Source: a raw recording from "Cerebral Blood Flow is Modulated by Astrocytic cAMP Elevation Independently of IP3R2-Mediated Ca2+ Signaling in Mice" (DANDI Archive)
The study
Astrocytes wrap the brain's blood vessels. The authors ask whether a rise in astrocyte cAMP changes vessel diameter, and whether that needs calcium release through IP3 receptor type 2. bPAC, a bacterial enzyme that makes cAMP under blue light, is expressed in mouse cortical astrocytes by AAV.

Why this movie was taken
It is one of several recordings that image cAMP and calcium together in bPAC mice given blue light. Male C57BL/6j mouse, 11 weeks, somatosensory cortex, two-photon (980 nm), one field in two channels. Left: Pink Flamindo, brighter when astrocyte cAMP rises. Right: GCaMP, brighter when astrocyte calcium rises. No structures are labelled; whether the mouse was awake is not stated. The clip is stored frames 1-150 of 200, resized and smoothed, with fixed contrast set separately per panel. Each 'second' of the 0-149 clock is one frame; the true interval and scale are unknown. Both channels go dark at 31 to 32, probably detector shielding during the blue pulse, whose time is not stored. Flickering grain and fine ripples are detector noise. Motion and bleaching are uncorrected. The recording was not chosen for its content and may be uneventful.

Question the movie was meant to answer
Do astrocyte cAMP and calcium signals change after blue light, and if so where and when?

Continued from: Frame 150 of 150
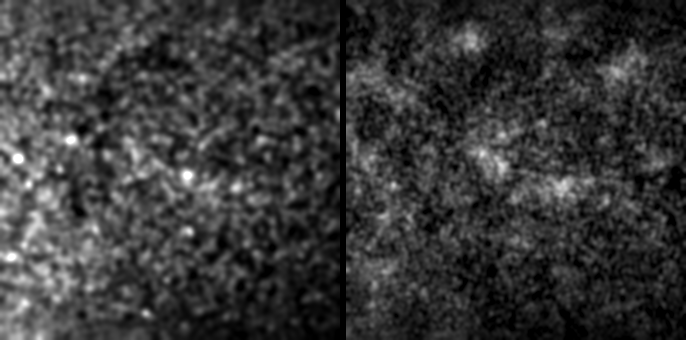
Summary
Astrocytes carry two linked messengers. cAMP is made by adenylyl cyclases, or here by light-driven bPAC, and removed by phosphodiesterases. Calcium is released from the ER, largely through IP3R2, or enters from outside, and pumps then clear it. From frames 1 to 40 the cells were at rest: GCaMP marked a few lasting patches, probably somata or thick branches, and Pink Flamindo showed no cell outlines. One dark frame, 32, changed nothing. After two dark frames, 41 and 42, probably the blue pulse, calcium was raised over the whole field in the first visible frame. GCaMP peaked at 44, had lost half its rise by 45 and was at rest by about 48, as expected if release stopped and pumps caught up. Pink Flamindo rose with it but fell more slowly, staying about 7% high until roughly frame 61. Small local calcium rises followed at 57 to 61. A second, weaker shared calcium rise ran from 130 to 136, peaking at 133, and began with a small tissue movement.

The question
Calcium changed clearly. GCaMP about doubled across the field by frame 43, in the first visible frame after the two-frame gap, most strongly in the central patches, with further sites at the edges and lower corner. cAMP probably rose a little: Pink Flamindo's fast peak matches GCaMP in place and proportion, so much of it may be bleed-through, but the excess at 46 and the smaller one to about 61 cannot come from calcium that had nearly or fully recovered. Baseline drift, or a direct effect of light on the sensor, could contribute. Two further recordings from this mouse and one of two from other mice show the same order, a fast calcium rise after the gap and a slower Pink Flamindo tail; the other showed calcium several frames later and little Pink Flamindo change. This repetition links calcium to the gap and probably to light, but without bPAC-free or no-light controls it does not show that bPAC or cAMP caused it.

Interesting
1. Pink Flamindo outlasts calcium after the first rise and not after the second. That is what bPAC-made cAMP after light, and none after an arousal-like event, would give. My confidence is moderate, since slow drift reaches about half that size. A cAMP-insensitive Pink Flamindo mutant, GCaMP-only tissue to measure bleed-through and bPAC-free mice would test it.

2. The second calcium rise began as the tissue moved by about 1% of the field's width and, at about a quarter of the first rise's displayed size, relit many of the same sites. I am confident of the rise and unsure of the cause. In awake mice, movement and startle drive such events through noradrenaline [PMC9352348]. Filming the animal, with α1-adrenergic block and IP3R2 knockout, would test it.

3. In the first rise, sites peaked and recovered at different times: the near edge was falling by 44 while the lower corner and top margin still climbed, and the central patches stayed bright longest. Branches may differ in ER release or pump capacity. My confidence is moderate, because fixed points show no sideways shift then; faster volumetric imaging, then SERCA block, would test it.

